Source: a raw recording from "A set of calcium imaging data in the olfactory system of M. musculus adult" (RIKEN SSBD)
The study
In vivo two-photon GCaMP imaging of the adult mouse olfactory system (sensory neurons, their axon terminals in glomeruli, mitral/tufted cells), comparing activity during nasal airflow and during odors at several dilutions.

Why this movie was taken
It is one recording of a mixture series made with periodic or continuous airflow. Here the label gives ethyl hexanoate + benzaldehyde 'EHXbz' 1:10000 (proportions unknown) and continuous airflow instead of sniff pulses; the odor itself may be pulsed. The target is olfactory bulb mitral/tufted cells, inferred to be dendrites in glomeruli; no label identifies individual structures. GCaMP (variant not recorded) brightens as calcium rises. Both panels show the same 509 x 24 µm strip, 0.66 µm per displayed pixel. Top: fluorescence, fixed contrast, lightly smoothed. Bottom: dF/F against the 41-46 s mean, blurred by 4 µm: black no change, red +30%, yellow +80%, white +150% or more, blue -25%, cyan -50%. Each of 188 frames averages 3 scans, 0.106 s apart, covering 41.0-60.8 s of a 315 s recording. Stimulus times are not recorded; the first of six presentations is inferred, from sampled trials of the series, at about 48 s. No motion or bleaching correction; detector offset not subtracted.

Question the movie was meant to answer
Does fluorescence along the strip change around the estimated odor time under continuous airflow, and if so where, when and in which direction?

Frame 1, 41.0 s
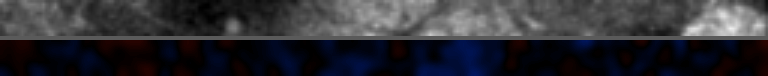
Mitral and tufted cells are the output neurons of the olfactory bulb, and the strip probably crosses the apical dendritic tufts they send into several neighbouring glomeruli. In mice, each glomerulus collects axons from sensory neurons expressing one odorant receptor type. Glutamate from these axons excites the tufts, while periglomerular and short-axon cells restrain both the terminals and the tufts. GCaMP therefore reports a balance: calcium rises with synaptic drive and spiking, and can fall below rest when inhibition silences ongoing firing. Sensory neurons also respond to air pressure, so nasal airflow alone can drive the circuit. Here steady flow removes the sniff rhythm, and the test is whether the ethyl hexanoate and benzaldehyde mixture, expected near 48 s, excites or suppresses particular glomeruli.

For now the tufts appear to be at their resting activity. Several bright domains, the brightest at one end, look like glomerular neuropil separated by dim gaps that may be vessels or poorly labelled tissue; resting brightness mixes GCaMP expression with calcium, so it does not rank activity. Most of the strip lies close to its 41–46 s mean. A mid-strip domain sits slightly below it, consistent with a modest fluctuation in spontaneous activity, though noise or small tissue movement could contribute.

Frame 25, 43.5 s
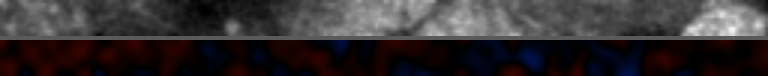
The tufts are still in their pre-odor resting state, with no sustained rise or fall anywhere along the strip. The mid-strip domain is the least steady: about 5% below its mean at 41.0 s, 5% above it near 41.4 s, below again by 41.8 s, lowest at about -9% near 42.1 s, and now back at baseline. Its swings are two to three times larger than those of its neighbours, so pixel noise alone is an unlikely explanation. Probably the tufts of sister mitral and tufted cells share spontaneous input within one glomerulus; in awake mice, the neurons of one glomerulus have similar basal calcium, with ongoing fluctuations (PMC13116878), and sister cells are known to be coupled by gap junctions and glutamate spillover. The strip stays in register, and a bright punctum elsewhere in it does not change contrast with these swings, so tissue movement is not supported as their cause, although a very local focus change cannot be excluded.

A thin process beside this domain brightened briefly near 43.1 s and has already faded, which could be a dendritic calcium transient or slight movement. The dip noted at 41.0 s was therefore part of this fluctuation, not lasting suppression.

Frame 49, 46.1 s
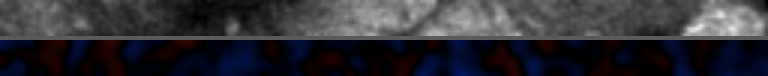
The mid-strip glomerulus, if that is what this domain is, produced small flickering bursts before the expected odor. Its neuropil rose about 5–7% above its mean, with patches near 14%, at 44.0, 44.3–44.4 and 44.8–44.9 s, falling back in between, and was slightly below its mean by 45.2 s. It rose about 6% again at 45.4 s and is about 3% below its mean now. The rises stopped near the domain's edges while the large neighbours showed no matching change. This strengthens the idea of input shared by sister tufts within one glomerulus, arising either from the circuit itself or from airflow-driven sensory axons. The domain neither shifted nor changed texture as its signal rose and fell, which argues against movement.

The thin process beside it brightened again at 45.7 s, after the domain had settled, and faded by 46.1 s. The process therefore probably has its own brief events, perhaps as a dendrite of a different cell, although its thinness makes it sensitive to focus. Nothing is sustained, and these small bursts set the background an odor response must exceed.

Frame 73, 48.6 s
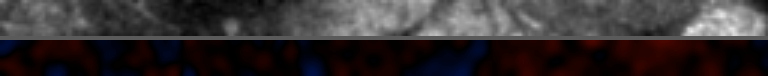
The mitral and tufted tufts show no clear odor response yet, even though the estimated onset has just passed. The mid-strip domain keeps wavering around its mean: it dipped about 5% at 46.9 s, rose about 5% at 47.1 and 48.4 s, and is slightly below again now. These swings match its pre-odor fluctuations, so the present dip is not evidence of inhibition.

The dimmer neuropil between this domain and the brightest glomerulus has been slightly raised at 46.5 s and 47.4–47.8 s, was near baseline at 48.2 s, and is weakly raised now. Because this began before the expected odor and amounts to only 2–5%, it is probably spontaneous or airflow-driven input. An early, weak response remains possible; GCaMP lags spiking, and odor must first reach the epithelium.

The thin process again brightens by a few percent as it sharpens. Brightening and coming into focus would look alike in so fine a dendrite, but other structures in the strip do not change with it, so its own small calcium events remain as likely as focus.

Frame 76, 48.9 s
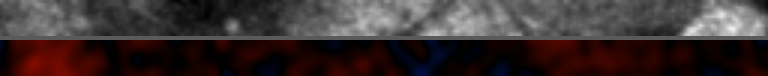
The tufts in the glomerulus-like domain at the end of the strip farthest from the brightest glomerulus have begun to gain calcium, making this the first candidate odor response. They were near their pre-odor mean through 48.8 s, then most of the domain rose together by about 10–15% within one frame, roughly three times its largest earlier fluctuation. Sister tufts sharing receptor-specific sensory input would be expected to switch on this way. Probably odor-driven glutamate release depolarised them, and calcium entered through NMDA receptors and voltage-gated channels during spiking.

The rise ends near the domain's edge without a matching jump in the mid-strip or brightest glomeruli, arguing against a whole-field brightness or focus change. Still, a single frame cannot exclude a spontaneous burst like the earlier mid-strip ones; persistence would favour odor. The mid-strip dip is already shrinking. The neuropil beside the brightest glomerulus is up about 5%, at the upper limit of its earlier range, so it may be starting to respond as well.

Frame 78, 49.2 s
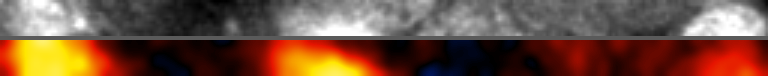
The odor mixture has now very probably reached the bulb: tufts in separate domains are gaining calcium in a staggered sequence. The first domain reached about 60% above baseline at 49.0 s and 80% at 49.2 s, far exceeding the earlier spontaneous bursts. A second domain, between it and the mid-strip domain, was nearly flat at 48.9 s, began rising at 49.0 s and now reaches about 75% where the strip cuts through its core. The brightest glomerulus follows more weakly, at about 30%.

The neuropil beside the brightest glomerulus joins them early. It rose to about 14% at 49.0 s, with patches above 20%, nearly three times its largest pre-odor fluctuation, and is already easing while the others still climb. Sensory axons carrying different receptors probably recruit these tufts with different strengths and delays; in other mice, glutamate input to mitral and tufted dendrites differs between glomeruli in onset latency and duration (PMC8059884). Which odorant drives each domain cannot be told here.

The mid-strip domain stays at or slightly below baseline, within its earlier fluctuations, so lateral inhibition is not shown. Its stillness between active neighbours makes a general focus shift an unlikely cause.

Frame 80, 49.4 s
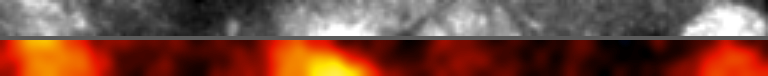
The odor-driven tufts are still active, but the earliest-responding domain is already past its first peak. That domain eased from about 80% to 70% above baseline by 49.3 s and fell to about 50% in the next frame. The second domain peaked at 49.3 s, near 85% in its core, and has eased to about 70%. The brightest glomerulus peaked near 38% and is now about a third above baseline. Periglomerular inhibition of the tufts and sensory terminals, sensory adaptation or the end of an odor pulse could trim the early peak, but none is shown. The fall is fast, but the GCaMP variant is not recorded, so speed alone does not make it an artefact.

The mid-strip tufts, still until 49.3 s, have now risen about 15% above baseline, twice their largest pre-odor burst. They are probably joining the odor response late, as their first domain neighbour declines. Nothing in the strip has shifted sideways by more than a fraction of a micrometre, so movement need not be invoked for the two opposite changes. The weak rise beside the brightest glomerulus has largely subsided.

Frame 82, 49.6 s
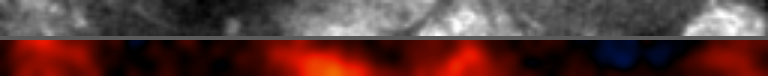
The first wave of odor-driven excitation is receding in the early responders while the mid-strip tufts take their turn. From 49.4 to 49.6 s the first domain's tufts fall from about 50% to 20% above baseline, the second domain's core from about 70% to 35%, and the brightest glomerulus from about 33% to 14%. Weaker sensory drive or feedback inhibition could let calcium be cleared.

The mid-strip domain instead rises to about 30% across its width at 49.5 s, with patches above 40%, then eases to about 20%. This is roughly four times its largest pre-odor burst, and it reaches half its peak about 0.35 s after the first domain. A similar delayed rise, about 0.3 s behind the first domain, appears in the three other mixture recordings of this series, so it is very probably an odor response. Slower sensory input, or release from early inhibition, could delay these tufts. The strip stays in register, and a nearby punctum keeps its contrast, so a focus shift is not supported.

Neuropil beside the brightest glomerulus is back at baseline; a faint patch about 5% below it lies within pre-odor noise and does not show inhibition.

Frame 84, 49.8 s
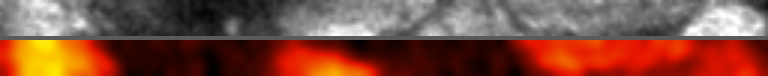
The odor-driven tufts rebound together, so the first wave was not the end of the response. At 49.7 s calcium signals were still low. One frame later the first domain jumps from about 17% to 64% above baseline, the second domain's core from about 24% to 44%, and the brightest glomerulus from about 9% to 27%. Renewed sensory input or release from inhibition could re-excite these cells; a rise this nearly simultaneous across glomeruli favours a shared drive, such as a second arrival of odor.

The neuropil beside the brightest glomerulus leaps from about 8% to 32%, with patches above 40%, six times its largest pre-odor fluctuation. It rose briefly with the first wave too, so it is a responding domain, here driven more strongly the second time.

The mid-strip tufts go the other way, falling from about 11% to 5%. Because their first-wave response peaked about 0.3 s after the first domain's, this opposite phase is explained by their delay and does not require reciprocal inhibition. A similar sequence recurs in the other mixture recordings, which makes movement an unlikely source.

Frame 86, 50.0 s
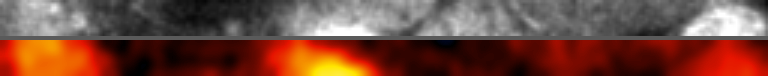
The odor-driven tufts are falling out of step again, as they did in the first wave. The first domain peaks near 67% at 49.9 s and drops to about 48%. The second domain's core climbs to about 70% and stays there, while the brightest glomerulus reaches about 33% before easing to 27%. In both waves the second domain and the brightest glomerulus peak slightly after the first domain, so each probably has its own timing of sensory input or local inhibition.

The neuropil beside the brightest glomerulus is the quickest to decline, falling from about 32% to 13% in 0.2 s. It also peaked first and faded first in the first wave, so a brief, early transient appears to be this domain's own response pattern rather than an effect of focus, and it appears in the other recordings of the series too.

The mid-strip tufts stay within their pre-odor range, at about 3–6%. They do not jump as the first domain falls, which weakens simple reciprocal inhibition, and a single uniform focus shift would not explain the separate time courses either.

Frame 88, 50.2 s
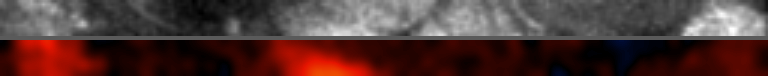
The odor-driven tufts are now losing calcium together, ending the second surge, although the response as a whole is not over. From 50.0 to 50.2 s the first domain steps down from about 48% to 20% above baseline, the second domain's core from about 68% to 31%, and the brightest glomerulus from about 27% to 9%. After their staggered peaks, this shared fall suggests a common cause, probably weaker sensory drive or inhibition spreading across glomeruli, with calcium then cleared from the dendrites.

The two surges begin about 0.75 s apart in the first domain, under nominally steady airflow. The other continuous-airflow recording shows the same interval, while the two with periodic airflow show about 0.65 s, close to their 0.6 s artificial sniff. A pulsed or uneven odor supply, or circuit feedback, could set the pace. The first domain has no such rhythm before the odor here, which makes breathing movement a poor explanation.

The mid-strip tufts rise only to about 10% at 50.1 s, just above their pre-odor range. This may be a weak, delayed echo of the second surge. Neuropil beside the brightest glomerulus returns to baseline, with no patch below its pre-odor noise.

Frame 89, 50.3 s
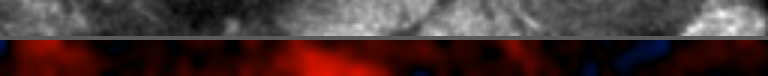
The odor-driven tufts continue to lose calcium, taking the first domain and the brightest glomerulus below the level they reached between the two surges. The first domain falls from about 20% to 11% above baseline, the second domain's core from about 31% to 23%, and the brightest glomerulus to about 4%. All three remain slightly raised, so the response is fading rather than finished. Synaptic drive has probably weakened, letting pumps and exchangers clear dendritic calcium, although GCaMP cannot separate loss of sensory input from added inhibition.

The neuropil beside the brightest glomerulus is at its mean on average. Its lowest patch is only about 7% below, no deeper than its pre-odor noise, so inhibition by active neighbours is not shown. The mid-strip tufts stay near baseline apart from a weak rise along one flank, within their pre-odor range.

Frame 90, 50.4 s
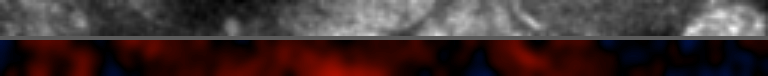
The odor-driven tufts are nearly back to their pre-odor calcium, so the second surge has almost run out. The second domain's core falls from about 23% to 14% above baseline. The first domain breaks into weak patches averaging about 6%, and the brightest glomerulus, the weaker responder, reaches its mean or just below. Small responses reach baseline sooner, so this order need not mean that the glomeruli switched off at different times. Weaker sensory input, added inhibition or both could let calcium clear.

The neuropil beside the brightest glomerulus stays around its mean, with only shifting flecks within its pre-odor noise, so there is no sign of focused inhibition as excitation ends.

The mid-strip flank and the thin process along it rise to about 10%, with patches near 16%. The process looks sharper at the same time. A dendrite gaining calcium would stand out more clearly, and a focus change in so fine a structure would look the same, so neither is established.

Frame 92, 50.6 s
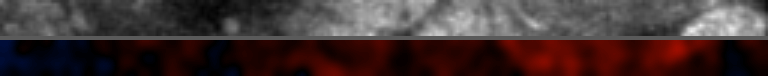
The first odor-responsive glomerulus has lost its gain while the neuropil beside the brightest glomerulus is becoming active again. The first domain's tufts fade by 50.5 s and now sit at or just below their pre-odor mean, too close to it to call inhibition. The second domain's core declines further, to about 7%.

The neuropil beside the brightest glomerulus rises over two frames to about 10%, with patches near 20%, twice its largest pre-odor fluctuation, and the rise extends to the mid-strip flank. It also rose sharply near 49.1 and 49.8 s, with the two surges. Those rises came and went within about 0.3–0.4 s, whereas this one builds without a surge in the first domain, so it probably has a different cause: slower synaptic drive through local excitatory circuits, or a late component of this domain's own odor input. Part of the increase hugs the bright glomerulus's border, where a tiny displacement would look like calcium, but the strip has not shifted and the broader rise is harder to explain that way.

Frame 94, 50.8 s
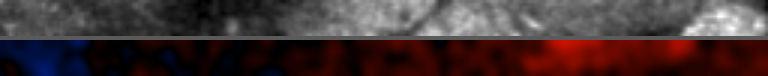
The first odor-responsive glomerulus has now fallen below its resting calcium. Its tufts average about 5% below their pre-odor mean at 50.7–50.8 s, with patches near 10%, just beyond the lowest level seen before the odor. A similar undershoot follows the surges in the other mixture recordings of this series, so it is more likely biology than chance. Loss of ongoing sensory drive or periglomerular inhibition could silence resting activity after strong excitation. In other mice, suppression of mitral and tufted cells was nearly always accompanied by a fall in their glutamate input, which favours lost drive (PMC8059884). However, 0.2 s is too short to call it lasting suppression.

The neuropil beside the brightest glomerulus does the opposite: it stays raised at about 13% and reaches about 18% in a patch well away from that glomerulus's border. This makes displacement of the border an insufficient explanation and supports local excitation, though still weak. Its third rise has therefore separated from the first domain's activity, so a single shared drive no longer explains both. The second domain is nearly at baseline.

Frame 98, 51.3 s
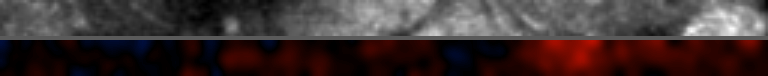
The tufts of the first odor-responsive glomerulus have climbed out of their post-response dip and are back near resting calcium. They stayed about 5% below their pre-odor mean through 51.1 s, shrank to a patchier dip at 51.2 s and were at baseline by 51.3 s. An undershoot of roughly 0.5 s after strong excitation fits a pause in ongoing sensory drive or brief periglomerular inhibition. It is shallow and not lasting suppression, but a similar dip recurs after the surges in the other recordings, so it is probably real.

The neuropil beside the brightest glomerulus instead keeps its calcium raised by about 12%, and by 17–19% in a patch near the mid-strip flank, while the part along the bright glomerulus's border fades. Having lasted about 0.7 s, this rise outlives its two brief earlier ones. Its steadiness favours weak, prolonged synaptic drive, perhaps delayed odor input or recurrent excitation. The other continuous-airflow recording shows the same slow wave, and the two periodic-airflow recordings only a much weaker one, which argues against chance drift. The second domain and the mid-strip tufts are near baseline.

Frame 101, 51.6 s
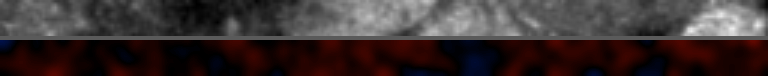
The last active neuropil, beside the brightest glomerulus, is now losing its calcium, so the strip as a whole is close to its pre-odor state. Its patch near the mid-strip flank falls from about 17% above baseline to 11% at 51.4–51.5 s, then to about 5% by 51.6 s. The rise therefore lasted about 1 s. Its return toward baseline argues against continuing slow drift, and the brightest glomerulus's border barely moves as it fades. Synaptic drive has probably weakened and calcium is being cleared.

The first domain's recovery holds: its tufts stay at or 1–3% above their pre-odor mean, with no renewed dip beyond noise and no third surge. The mid-strip tufts also stay within their pre-odor range.

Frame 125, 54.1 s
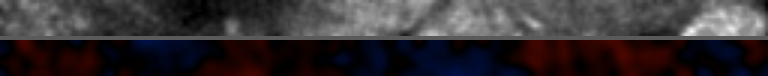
The odor-responsive glomeruli have settled near resting calcium, with no third surge. The first domain and the second domain's core keep a weak tail of about 2–5% until about 53.7 s, with a brief rise to about 9% in the second core near 51.8 s, and are then at their pre-odor means. The strong excitation thus lasted about 1.5 s and left no lasting suppression there; slow calcium clearance or weak residual drive could leave such a tail.

The mid-strip tufts dip about 3–5% below their mean at 52.4, 53.0–53.1 and 54.1 s, rising about 5% above it in between. They wavered similarly before the odor, so this is probably resumed background fluctuation rather than odor-evoked inhibition. The neuropil beside the brightest glomerulus keeps a weak gain of about 5% and reaches about 7–9% near 53.4 s, but falls with the mid-strip tufts at 53.0 s, so the two do not oppose each other consistently. The thin process brightens by about 10% near 53.9 s on its own.

These late changes are smaller than the neuropil's rise near 51 s, which therefore still looks like a delayed part of its odor response.

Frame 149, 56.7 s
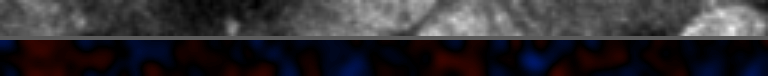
The mid-strip tufts have produced another small burst, while the odor-responsive first and second domains show only shifting patches around rest and no renewed response. The mid-strip domain stays about 5–7% below its pre-odor mean from 54.2 to 54.9 s, nearly recovers at 55.1 s, dips again at 55.5 s, rises briefly at 55.8 s, and climbs to about 11% above it at 56.4–56.5 s, with patches near 19%. It has lost most of that gain by 56.7 s. This resembles its pre-odor bursts in place and is only slightly larger, and it is about a third of the rise that followed the odor, so spontaneous input shared by sister tufts is more likely than delayed odor drive or a rebound from inhibition.

The neuropil beside the brightest glomerulus stays within its pre-odor range through most of both the dip and the burst, so it does not oppose the mid-strip tufts. The thin process is clear at 55.8 s and faint at the burst, but its changes do not follow the mid-strip signal overall, and the domain's own texture does not change with its brightness, so movement is not supported as the cause.

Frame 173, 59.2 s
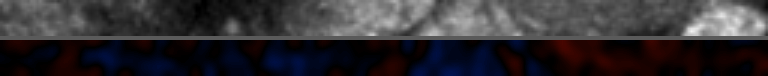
The odor-responsive first and second domains stay near resting calcium, with only weak, shifting patches and no third surge. About 9 s after the last surge ended, their tufts have neither been re-excited nor clearly suppressed, so the mixture's lasting mark here is small.

The mid-strip tufts still fluctuate largely alone: about 6% below their pre-odor mean at 57.1 s, 6% above it at 57.5 s, 7% below at 58.0 s, then mostly shallowly low through 59.2 s. These swings match their pre-odor size and are probably ongoing spontaneous input.

The neuropil beside the brightest glomerulus touches about 6% at 57.5 s together with the mid-strip tufts, returns to its mean near 58.6 s and is about 3% above it now, close to its pre-odor range, so no tonic drive needs to be proposed. The brightest glomerulus is raised by only 3–5% at 58.4–59.0 s. Bleaching would lower such signals, so weak activity or slow focal drift is likelier.

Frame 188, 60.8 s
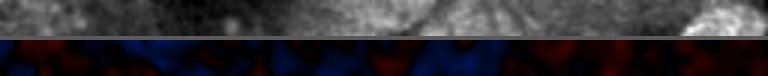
The tufts end this stretch close to rest, still fluctuating locally and with no third odor surge. The mid-strip tufts dip about 7% below their pre-odor mean at 60.0 s, rise about 6% above it at 60.5 s and are low again by 60.8 s, matching their pre-odor behaviour.

The neuropil beside the brightest glomerulus stays within a few percent of its mean. The brightest glomerulus stays up about 5% through 60.6 s, then eases to 2%. The second domain's core slips to about 8% below its mean at 60.4 s and recovers to about 3% below; bleaching, slow drift or reduced resting activity could each produce so small a change, so it is not evidence of inhibition.

Around the estimated odor time, then, the mixture probably excited the first and second domains strongly, the brightest glomerulus and its neighbouring neuropil more weakly, and the mid-strip domain briefly and about a third of a second later, within roughly 1.5 s; a slower neuropil wave followed. Lasting suppression is not shown. Repeat presentations and a blank would have to confirm this.

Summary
Sensory axons carrying one receptor type converge on a glomerulus and excite the mitral and tufted dendrites there, while local interneurons restrain both. GCaMP reports the resulting dendritic calcium. From 41.0 to 48.8 s the tufts stayed near rest, apart from small bursts in the mid-strip domain, about 5–8% on average. At 48.9 s the domain at the end farthest from the brightest glomerulus switched on. By 49.3 s it and a second domain had gained about 80%, the brightest glomerulus nearly 40%, and the neuropil beside it had peaked early at about 14%. Probably odor-driven glutamate release depolarised these tufts. The mid-strip tufts followed late, peaking near 30% at 49.5 s as the others declined. A second surge began at 49.7–49.8 s, now with about 32% in the neuropil, then calcium declined together by 50.2 s and was nearly gone by 50.6 s. The first domain dipped about 5% below rest until about 51.2 s, while the neuropil stayed raised by about 12% from 50.6 to 51.5 s. Afterwards a weak tail faded by about 54 s, and only local fluctuations continued to 60.8 s.

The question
Yes, fluorescence changes soon after the estimated odor time, although its link to odor remains inferred. It rises strongly in two domains, moderately in the brightest glomerulus and the neuropil beside it, and briefly and later in the mid-strip domain, between 48.9 and about 50.5 s (frames 49.2, 49.5 and 49.8 s against 41.0 s). The mid-strip rise is about four times its largest pre-odor burst. Decreases are shallow: the first domain's undershoot is small and brief, and lasting suppression is not shown. The strip stays in register to within a fraction of a micrometre, and three other mixture recordings of the series show the same two surges, the late mid-strip rise and the undershoot, so movement or chance is unlikely. Attribution to odor remains probable, because stimulus time is inferred, only the first presentation is seen and there is no blank. Percentages are lower limits, since detector offset was not subtracted.

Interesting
1. Two surges began about 0.75 s apart under nominally continuous airflow, as in the other continuous recording, against about 0.65 s in the two recordings with a 0.6 s artificial sniff. Airflow may therefore set the interval when it is pulsed, with uneven odor supply or circuit feedback pacing it otherwise. I am confident of the surges, but not of their cause. Recording odor concentration and nasal flow would separate these.

2. The mid-strip tufts reached half their peak about 0.35 s after the first domain, and 0.3–0.35 s after it in the other recordings. They may receive later sensory input or be held back by early inhibition. I am fairly confident of the delay. In other mice, glutamate input to these dendrites varies in latency between glomeruli (PMC8059884), so imaging glutamate alongside calcium would tell which.

3. After the surges the first domain undershot rest while the neuropil beside the brightest glomerulus carried a slow wave of about 1 s, also clear in the other continuous recording but weak under periodic airflow. Lost sensory drive or inhibition could explain the dip, and prolonged local excitation the wave. My confidence is moderate for both events and low for their mechanisms. The remaining presentations, and blocking GABA receptors, would test them.

